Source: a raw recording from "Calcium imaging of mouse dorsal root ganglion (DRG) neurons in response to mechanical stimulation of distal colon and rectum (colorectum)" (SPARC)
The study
The authors image whole DRGs, ex vivo but still connected to the colorectum, to characterise colorectal sensory neurons and map where they lie in thoracolumbar and lumbosacral ganglia. The gut is distended, sheared by fluid flow, then exposed to chemicals.

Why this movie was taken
It is one of many recordings across ganglia, mice and stimuli, not chosen for its content. It shows the T13 ganglion of a male mouse (20.1 weeks, saline group); the file name indicates mucosal shear, fluid flow along the colorectal lining. VGLUT2 sensory neurons express GCaMP6f (brighter when calcium rises); only a small share serve the colon. Top: widefield fluorescence, reduced in size. Bottom: same field, aligned, each spot's rise over its baseline relative to its surroundings (black none, white 4%), lightly smoothed. It hides field-wide changes; focus shifts, movement or debris can light it up, and rings or crescents are probably dust. 173 frames, 0 to 31.0 s, one kept in 18, so brief events may be missed. Stimulus onset and scale are not recorded; the record's frame rate does not fit this file.

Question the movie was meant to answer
Do any neurons in this ganglion change their calcium signal during mucosal shear, and if so where and when?

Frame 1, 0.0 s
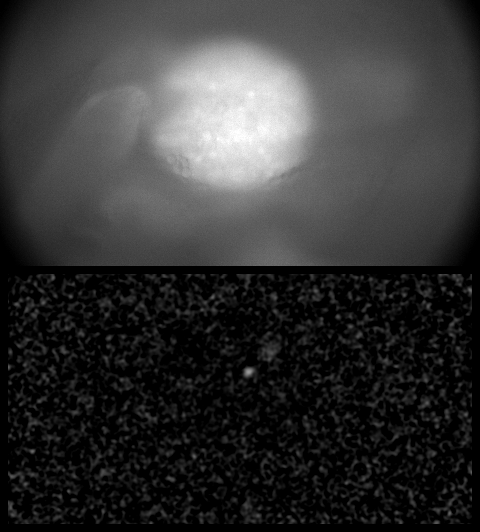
The T13 ganglion holds the cell bodies of sensory neurons, each with one axon that splits toward the periphery and the spinal cord. Most serve body wall, skin or muscle; a few send endings to the colorectum through, most likely, the splanchnic nerves. When fluid shears the mucosa, mechanically gated channels in those endings can depolarise them. If spikes travel back and invade the soma, voltage-gated calcium channels open and GCaMP6f brightens, so a responding colonic afferent should appear as a single cell-sized flash among silent neighbours. VGLUT2 drives the sensor in most sensory neurons, so the whole rounded ganglion glows at rest, with some somata resolved as brighter or ring-like profiles and the rest blurred by out-of-focus light.

Nearly all of the ganglion is quiet now, its map no different from the noise outside it. One compact, roughly soma-sized spot near the ganglion's centre already stands above baseline, probably a neuron with raised calcium, and a fainter, broader patch lies beside it, perhaps a deeper, blurred cell. Because the spot is up in the first frame and shear onset is unknown, it could reflect spontaneous firing, an earlier event still decaying, or a response already under way. Its time course should help separate these from a focus effect.

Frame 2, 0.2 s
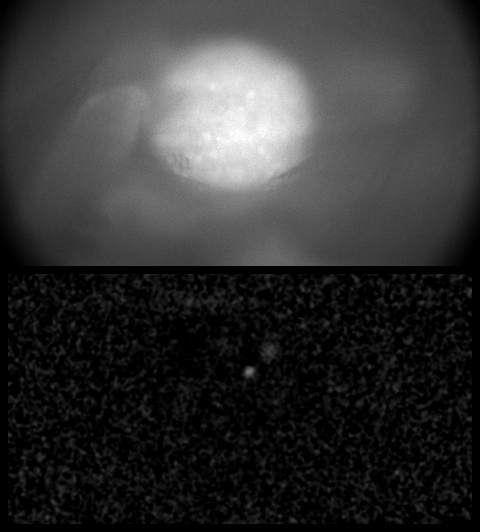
The same two spots in the ganglion remain above baseline, and no other neuron has joined them. The compact, soma-sized one near the centre holds its place and is perhaps slightly dimmer, though the dip is too small to call a decay. The broader patch beside it is still there while the grain across the whole field, including outside the ganglion, has weakened. It is therefore unlikely to be random noise, and a deeper, blurred soma remains a reasonable guess.

Persistence over one interval does not identify the cause. Calcium that entered with a few spikes takes time to be pumped out and buffered, and a DRG soma can stay bright well after firing stops, so both continued firing and slow clearance fit. A small focus offset could also persist like this. The rest of the ganglion shows no sign of recruitment, so there is no evidence yet of a shear response.

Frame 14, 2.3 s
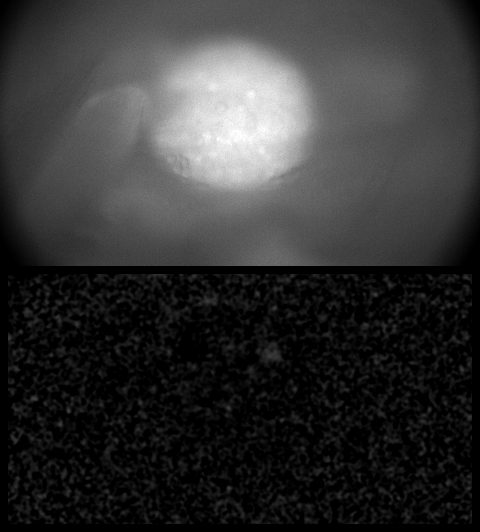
The neuron near the ganglion's centre has probably fired twice and is now clearing its calcium. Its compact spot fell from about 2.6 to 1.2% over the first 0.5 s, jumped back to 2.6% at 0.7 s, then weakened steadily from 1.1 s and is barely above the grain now. A fall, an abrupt return and a second fall over roughly a second fit two bouts of spikes, each admitting calcium that pumps, exchangers and intracellular stores then draw down. A small remnant of about 0.7% may still be clearing.

The broader patch beside it has lost less and still stands out. One spot fading while its neighbour holds argues against a shared focus shift and favours a real transient in the compact cell. The patch itself could be a deeper neuron with sustained calcium, or a lasting optical offset. Another faint, blurred patch in the upper half rose briefly around 2.0 s, too close to the noise to count as a recruited neuron. So this looks mainly like one cell's activity ending, with no visible sign of shear onset.

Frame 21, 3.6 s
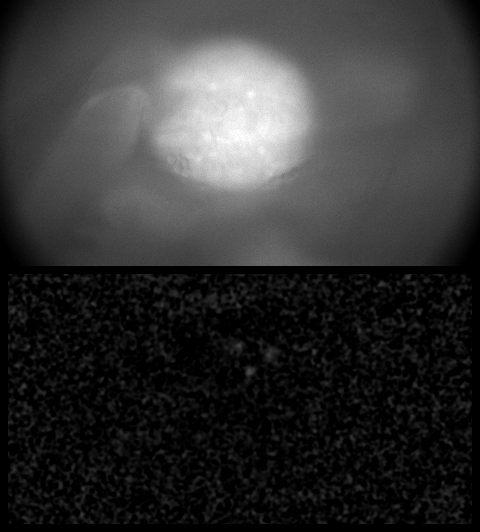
A soma near the ganglion's centre has abruptly raised its calcium, probably because a short burst of spikes opened its voltage-gated channels. Its compact spot was absent at 2.9 s, clear by 3.2 s and still up now, perhaps slightly weaker. A rise within one sampling interval followed by slower loss is what GCaMP6f shows after brief firing. It lies about where the earlier transient faded, so this is probably the same neuron firing again, which would suggest intermittent activity.

A second, fainter soma-sized spot a short distance away stood out from about 3.4 s and persists, so another neuron may have joined. Its signal is close to the grain, so I hold this loosely. The broader patch stayed up throughout, and its steadiness makes a shared focus shift an unlikely cause of the new spots. Shear could be driving these cells, but spontaneous firing fits as well, since the first transient preceded any identifiable onset. The rest of the ganglion remains silent.

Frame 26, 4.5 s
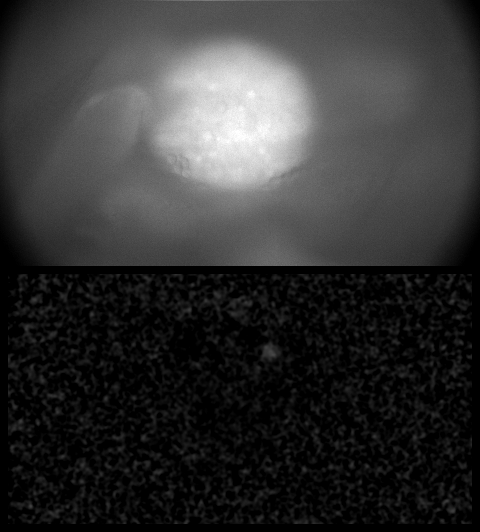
The neuron near the ganglion's centre has probably stopped firing again and cleared its calcium. Its compact spot weakened from 3.8 s, was faint at 4.0 s and merged with the grain by 4.1 s, so this elevation lasted only about a second. Its position matches the first transient to within a small fraction of a soma's width, so separate short bursts in one cell are the best reading. The fainter neighbour faded over the same period, leaving its recruitment doubtful.

The broader patch has instead become slightly stronger since about 4.0 s, to roughly 1%, and now stands out alone. It is still about twice as wide as the compact soma, as a deeper, blurred cell or a small cluster would be. If it is neuronal, calcium entry is probably outpacing clearance, as continued or renewed firing would cause. The sharpness of the ganglion's cells has not measurably changed, which makes refocusing a less likely cause of this gain, though a small shift is not excluded. With one cell falling while another site rises and the rest silent, no coordinated response to shear is evident.

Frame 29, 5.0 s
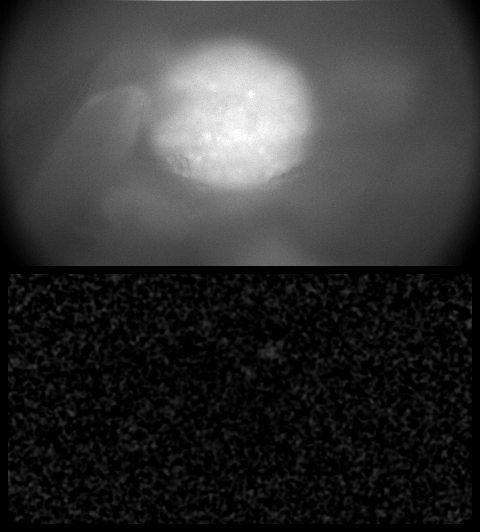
The one signal left in the ganglion, the broad patch, is probably starting to lose calcium. It stayed up through 4.7 s and loosened slightly by 4.9 s, and at 5.0 s it is dimmer and more ragged, though still above the grain. If it is neuronal, calcium entry no longer keeps pace with extrusion and uptake into stores, as expected when firing slows or stops. The drop is small and rests mainly on one frame, so I would not call it the end of a transient. The gain since about 4.0 s therefore looks temporary, which would fit a modest burst on top of sustained calcium.

A very faint spot beside it at 5.0 s is no stronger than the noise on its own, but it falls where the compact neuron fired earlier, so that cell may be admitting a little calcium again. The rest of the ganglion stays silent, and nothing here marks the onset of a shear response.

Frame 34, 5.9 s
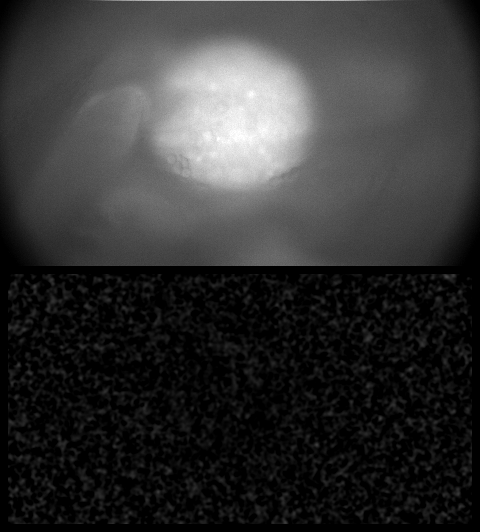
The ganglion has gone quiet: the last cells with raised calcium have probably stopped firing and cleared it. The broad patch, up since the first frame, kept fading from 5.0 s, was barely there at 5.4 s and is now lost in the grain. If it is neuronal, its sustained calcium entry has ended and extrusion has caught up. Its loss also argues against a fixed optical offset.

The compact neuron near the centre meanwhile fired once more. The faint spot of 5.0 s was clearest around 5.2 to 5.4 s, at about 1%, before fading by 5.8 s. It lies at the same place as this cell's earlier flashes, and each later bout has been smaller than the opening ones, so fewer spikes probably reached the soma each time.

The outlines of the somata at the ganglion's edge have stayed equally sharp, so focus drift is an unlikely cause of the fading. Such staggered, weakening activity ending in silence still looks more spontaneous than shear-driven, although a fading response to an earlier stimulus cannot be excluded.

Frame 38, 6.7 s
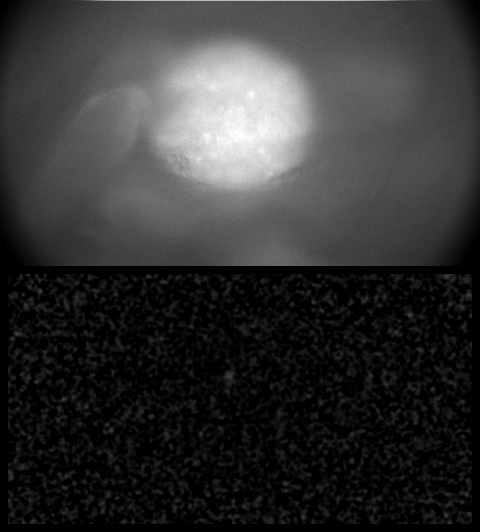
The ganglion stayed silent for most of this interval, and a second central neuron may now be starting to raise its calcium. No cell-sized signal held from 5.9 to 6.5 s, so any spiking was too sparse to load a soma visibly. A faint, roughly soma-sized spot then stands out at 6.7 s. It is weak, but background grain is lower over the bright ganglion than outside it, so even a small local rise carries some weight there. It lies more than two soma widths from the intermittently active neuron, closer to the exact centre, so it is a different cell, perhaps admitting calcium with a few new spikes.

One frame cannot establish that. The sharpness of the edge somata has not changed since 5.9 s, which makes refocusing a less likely source. With no other neuron joining, there is still no sign of a shear response.

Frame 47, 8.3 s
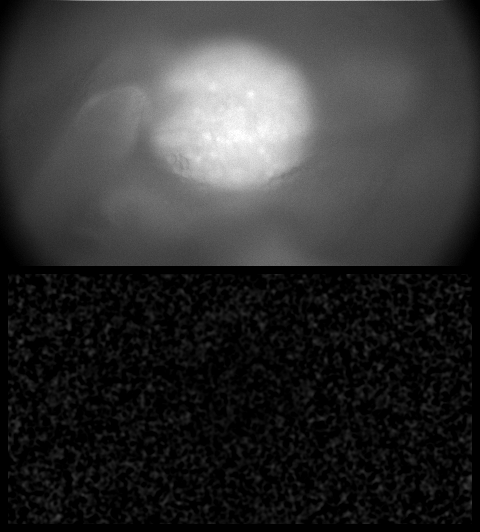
This second neuron, almost at the ganglion's centre, probably fired a few spikes and then cleared the calcium. Its spot was brighter at 6.8 s in the same place, up about 1.3%, had mostly faded by 7.2 s, left only a trace at 7.6 s and was gone by 7.8 s. Several successive frames at one soma-sized site make chance grain unlikely. The quick rise and slower loss suit a small calcium load being extruded and buffered.

A fainter point at the ganglion's margin rose for about two frames around 7.0 to 7.2 s. It is no larger than the strongest noise, so I do not count it as a recruited cell.

The ganglion is then silent through 8.3 s, with its cells as sharp as before. Separate neurons rising briefly, one after another, favour intermittent spontaneous firing over a common response to shear, though afferents with different thresholds could do the same.

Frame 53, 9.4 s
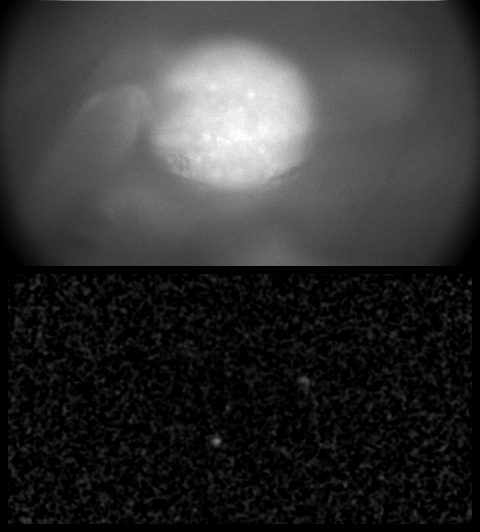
Two sites away from the centre have probably begun to raise their calcium almost together, after the ganglion stayed silent to 9.0 s. One faint spot at the ganglion's margin appeared at 9.2 s and persists at 9.4 s. A brighter, compact, roughly soma-sized one, a couple of soma widths inside the lower margin, is clear only at 9.4 s, with at most a trace just before. It has already risen by about 2.5%. A rise this abrupt fits a short burst of spikes invading the soma and opening voltage-gated calcium channels.

The lower cell is the stronger candidate, though it rests mainly on one frame. The marginal spot is broader and lies where brightness falls steeply, but the tissue has barely moved, so simple displacement is an unlikely cause of its rise. A still fainter dot near the centre is too close to the grain to count.

Near-coincident rises at separate sites are what a shared drive such as shear would produce, but two spontaneously active cells could coincide. Most of the ganglion remains silent.

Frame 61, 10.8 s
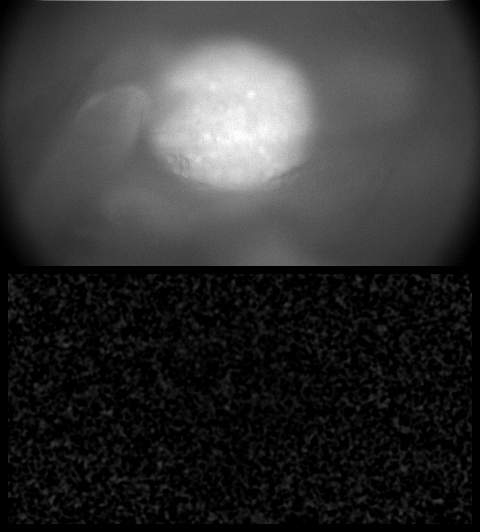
The neuron near the ganglion's lower margin probably fired a brief burst and then cleared its calcium. Its compact spot persisted and strengthened slightly at 9.6 s, weakened by 9.9 s, left at most a trace at 10.1 s and was gone by 10.3 s. Holding one soma-sized site across several frames makes chance grain unlikely. Edge somata are equally crisp at 9.4 and 10.8 s although the spot has vanished, so a simple focus change explains it poorly.

The marginal spot was already fading at 9.6 s and was lost by 9.9 s. Its neuronal origin remains doubtful, and its earlier peak weakens the case for a shared drive. A weak patch around 9.7 to 10.3 s falls on the central neuron that rose at 6.8 s, so that cell may have admitted a little calcium again, at about half its earlier size.

The ganglion is then silent. In mouse colon, mucosal afferents are generally silent at rest and answer light stroking with a brief burst [PMC6288476], so a transient this short would suit one, but a single isolated event does not separate that from spontaneous firing.

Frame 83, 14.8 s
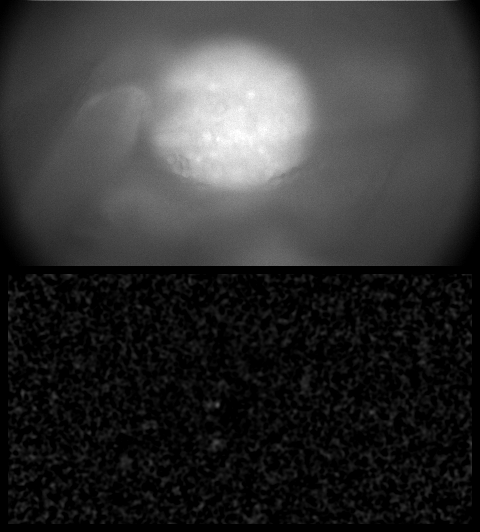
Two adjoining somata near the ganglion's centre may be holding raised calcium, after apparent silence to 12.1 s. A faint point appears on one profile at about 12.4 s, the adjoining one is the brighter at 13.5 to 13.9 s, and the first leads again by 14.4 s, each up by roughly 1%. Lasting more than two seconds makes chance grain unlikely and, if neuronal, would mean repeated spikes kept calcium entering as fast as it was cleared. Neither is any of the cells that fired earlier.

The profiles taking turns fits two separately active neurons better than one shared focus shift, and the edge somata are no less sharp than at 10.8 s. One of the pair also brightened slowly for a few seconds beforehand, so a gradual optical change remains possible.

The neuron near the lower margin probably began firing again at 14.6 s. Its spot is at the same soma as the 9.4 s flash and rises to about half that size. A patch at the ganglion's margin, where a spot accompanied that flash, is just becoming visible too. A repeated pairing would be interesting, but shear remains unproven.

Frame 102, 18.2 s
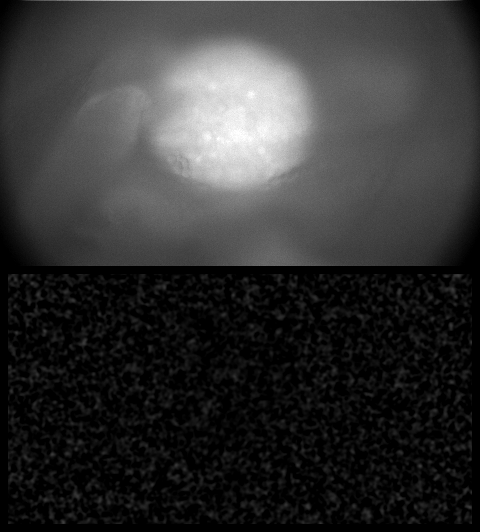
The two neighbouring somata near the ganglion's centre have lost their raised signal. If it was calcium, their firing slowed and extrusion and uptake into stores caught up. The paired points were strongest around 15.3 s, merged into a softer patch by 15.9 s, were faint at 16.6 s, left at most a trace at 17.1 to 17.7 s and are gone at 18.2 s. Lasting roughly four seconds from about 12.4 s, this was a longer elevation than the earlier brief bursts. Both profiles still stand out in the resting fluorescence, as sharp as before, which favours calcium over refocusing. So small and slow a change remains uncertain.

The neuron near the lower margin held its second, weaker transient through 15.1 s and had cleared it by 15.3 s, about half a second after it began. The marginal site brightened with it around 15.0 s, as it had beside this cell's flash at 9.4 s. That could mean a shared input, but the marginal signal is close to the noise. The whole ganglion is now silent, with no sustained or spreading response to shear.

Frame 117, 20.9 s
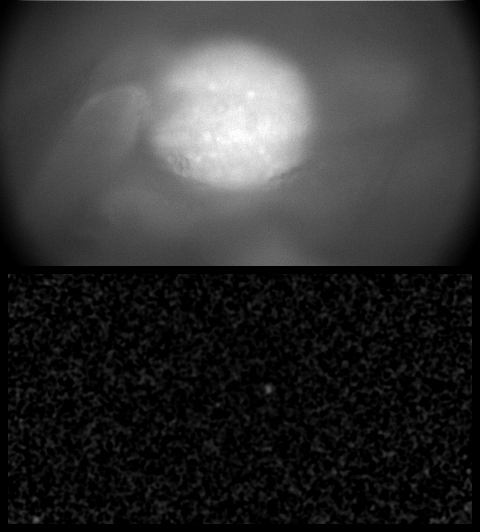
One soma partway between the ganglion's centre and its margin has probably fired twice, the second time slightly more strongly. No cell stood out through 19.5 s. A roughly soma-sized spot was clear at 20.0 s, sank almost into the grain at 20.5 s, then returned at the same place, brighter and more compact, at 20.9 s, up about 1.5%. A small calcium load partly cleared and then topped up by a further burst would give this sequence. It resembles the repeated firing of the first neuron, but it lies nearly three soma widths from that cell, so this is a different neuron.

The ganglion's cells are no sharper or softer than at 18.2 s, and no profile has visibly changed at the active site, which favours calcium over focus. No other neuron in the ganglion has clearly joined. A lone colonic afferent answering shear could look like this, but so could spontaneous activity.

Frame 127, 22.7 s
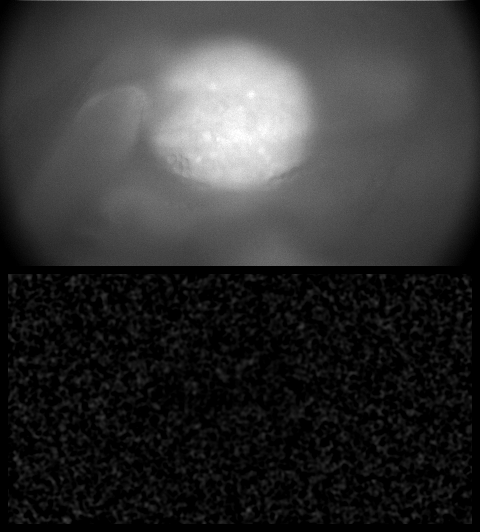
The neuron between the ganglion's centre and its margin has probably stopped firing and cleared its calcium. Its compact spot held through 21.3 s, was dimmer by 21.4 s, left at most a trace at 21.8 s and was gone by 22.2 s. A soma that keeps its place while brightening abruptly and then fading over about a second fits a second burst followed by extrusion and uptake into stores.

A second soma, near the ganglion's centre, may have admitted a little calcium as the first was fading. A faint point there was barely visible at 21.3 s, clearest at 21.4 to 21.6 s and lost after 21.8 s, so I hold it loosely. It lies beside the cell that rose at 6.8 s rather than exactly on it. The lag between the two signals suggests separate firing more than a shared focus change, and cell outlines across the ganglion stayed equally sharp.

The ganglion is now silent. If shear is under way, it is not holding any visible neuron in sustained activity.

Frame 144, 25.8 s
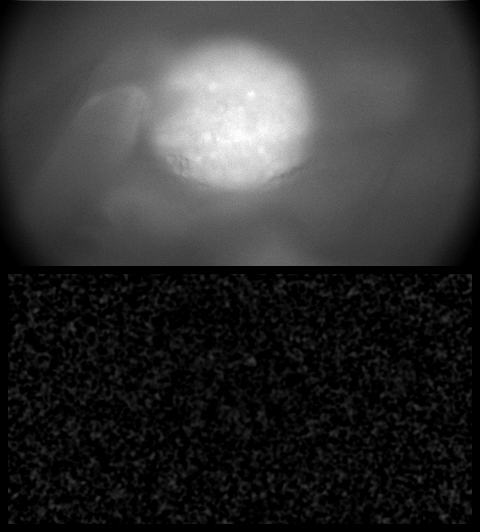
A neuron almost exactly at the ganglion's centre has probably fired a longer train of spikes and cleared its calcium. Its soma-sized spot was at most a trace at 23.2 s, compact and clear from 23.6 s, peaked near 1.8% at 24.5 s, weakened from 24.7 s and was gone by 25.2 s. A build-up and plateau of about a second, then removal within half a second, would need several spikes and not just one. It sits exactly where the faint point appeared at 21.4 s, so that was probably this cell's smaller first bout. It is not the neuron that fired in the opening seconds, which lies more than a soma width away. A fainter point beside it at 24.7 s lasted one sampled frame, so I do not count a second neuron.

A weak spot has since appeared in the upper half at 25.2 s and persists at 25.8 s. It coincides with a soma that is already bright at rest and has been brightening slowly since early in the recording, so gradual optical drift could produce it as readily as calcium.

Most of the ganglion remains silent. One more brief transient in a single cell still does not identify a shear response.

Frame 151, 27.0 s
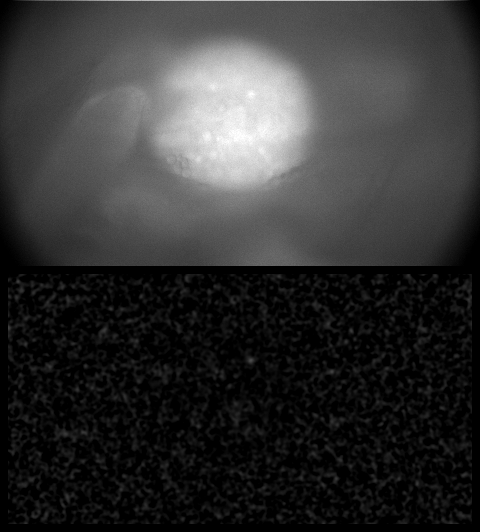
No neuron has fired a new, distinct transient; the upper soma that stood out at 25.8 s is brightening too gradually to read as a burst. Its spot has stayed in exactly the same place, standing out best at 26.3 and 26.9 s, so chance grain is unlikely. But this resting-bright cell has gained about 2% over its surroundings since the first seconds, mostly in the first several, and the latest step adds only about half a percent.

A few other somata that are bright at rest have crept up too, by 0.6 to 0.8%, while most have stayed level. Slow optical drift, or out-of-focus haze bleaching faster than a sharp cell, would do this without calcium. A slow rise in resting calcium, or occasional spikes admitting slightly more than pumps and stores remove, cannot be excluded. There is no abrupt rise and fall like the earlier bursts.

A diffuse patch just below the centre from about 26.7 s lies over the brightest tissue and could be blurred deep cells. No other neuron has clearly joined, so a shear response remains unproven.

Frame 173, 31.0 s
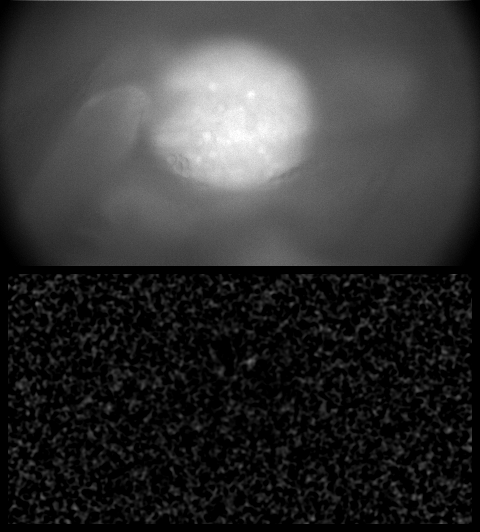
One site left of the upper bright soma, near the ganglion's middle, probably fired a last burst before the recording ended. It rose by about 1.3% within one sampling interval at 28.7 s, held until about 29.2 s and was back at baseline by 29.7 s. Its irregular outline is nearly two soma widths across, so a deep, blurred neuron or two neighbouring somata could be responsible. The abrupt start and rapid clearance fit spikes better than drift. Faint traces close by at 28.3 s and after 29.7 s lie a little apart from it and may be noise or another cell. A faint lower spot around 29.7 s sits on another slowly brightening soma and is not a clear transient.

The upper soma still stands out at 31.0 s, when grain has risen across the whole field. Its slow, unbroken gain continues, as in a few other resting-bright cells, so drift or uneven bleaching is a better explanation than about six seconds of sustained firing.

Overall, a few different cells showed small, staggered transients, several of them repeating at their own site. With no known onset and no sustained, widespread recruitment, none can be assigned to mucosal shear.

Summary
Each T13 sensory neuron sends one axon branch toward its target and another toward the spinal cord. Spikes that invade the soma open calcium channels, so GCaMP6f brightens and then dims as pumps and stores remove the calcium. Most of the ganglion stayed silent, while a few separate soma-sized sites probably rose, each by only 1 to 3%. A neuron off the centre was up at 0.0 s, rose again at 0.7, 3.2 and 5.2 s, at the same place and less strongly with time, then stayed quiet. A broader neighbouring patch persisted until about 5.4 s. A different, more central cell rose at 6.8 s and perhaps weakly near 10 s. A cell near the lower margin flashed at 9.4 s and again, at half size, at 14.8 s, each time with a doubtful marginal spot. Two adjoining central profiles rose from about 12.4 to 16.6 s. Another soma rose at 20.0 and 20.9 s, a central one at 23.6 to 24.7 s, and a blurred site near the middle at 28.7 s. Cell sharpness did not measurably change and the tissue barely moved. A resting-bright upper soma gained slowly throughout, most likely from drift or uneven bleaching.

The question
Partly. Several neurons probably changed their calcium signal, but the movie does not show that shear caused it. The best candidates are the off-centre cell from 0.0 s, the lower marginal cell at 9.4 s, the soma between centre and margin at 20.9 s and the central cell at 23.6 to 24.7 s; the 6.8 and 28.7 s sites are smaller. The signals were staggered, and the first preceded any identifiable onset. Few shear responders are expected here: mucosal afferents were only about 4% of mechanosensitive splanchnic afferents in mouse colon, and muscular-mucosal ones were found only in the pelvic pathway [PMC6288476]. Earlier work in lumbosacral ganglia counted a transient when signal rose 3% within 200 ms [PMC6513768]; these events, measured here at reduced size and sampling, reach about that at best. In a probable distension recording of the same ganglion and focal layer, similar isolated transients occur, one soma reaching almost 4%, so such activity is not peculiar to flow. Without stimulus timing or a no-flow control, spontaneous firing fits as well. Brief responses between sampled frames, or cells hidden by blur, could have been missed.

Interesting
First, transients came at different sites without a common start, and several cells repeated. They could be ongoing firing, perhaps provoked by dissection, or afferents with different thresholds. Mucosal afferents are usually silent at rest [PMC6288476], so repeated firing before flow would point to other classes. I am fairly confident that the clearest are neuronal. Recordings before flow, timed repeats, tetrodotoxin and cutting the colonic nerve supply would separate the causes.

Second, the faint cell that rose at 3.6 s lies at the same place as one that rose by almost 2% in the distension recording. It may respond to both stimuli or simply be active at any time. My confidence is moderate that it is one cell and low about what drives it. Alternating flow, distension and rest in one focal plane would test it.

Third, the flash at 0.0 s fell on a spot no brighter at rest than its surroundings, and the central cell at 24 s on one only slightly brighter, while the most conspicuous somata showed only slow change. Resting brightness may therefore report sensor expression or depth more than activity. I am fairly unsure, given the blur and few events. A calcium-insensitive red reference and retrograde tracing from the colorectum could test this and show whether the active cells serve the gut.

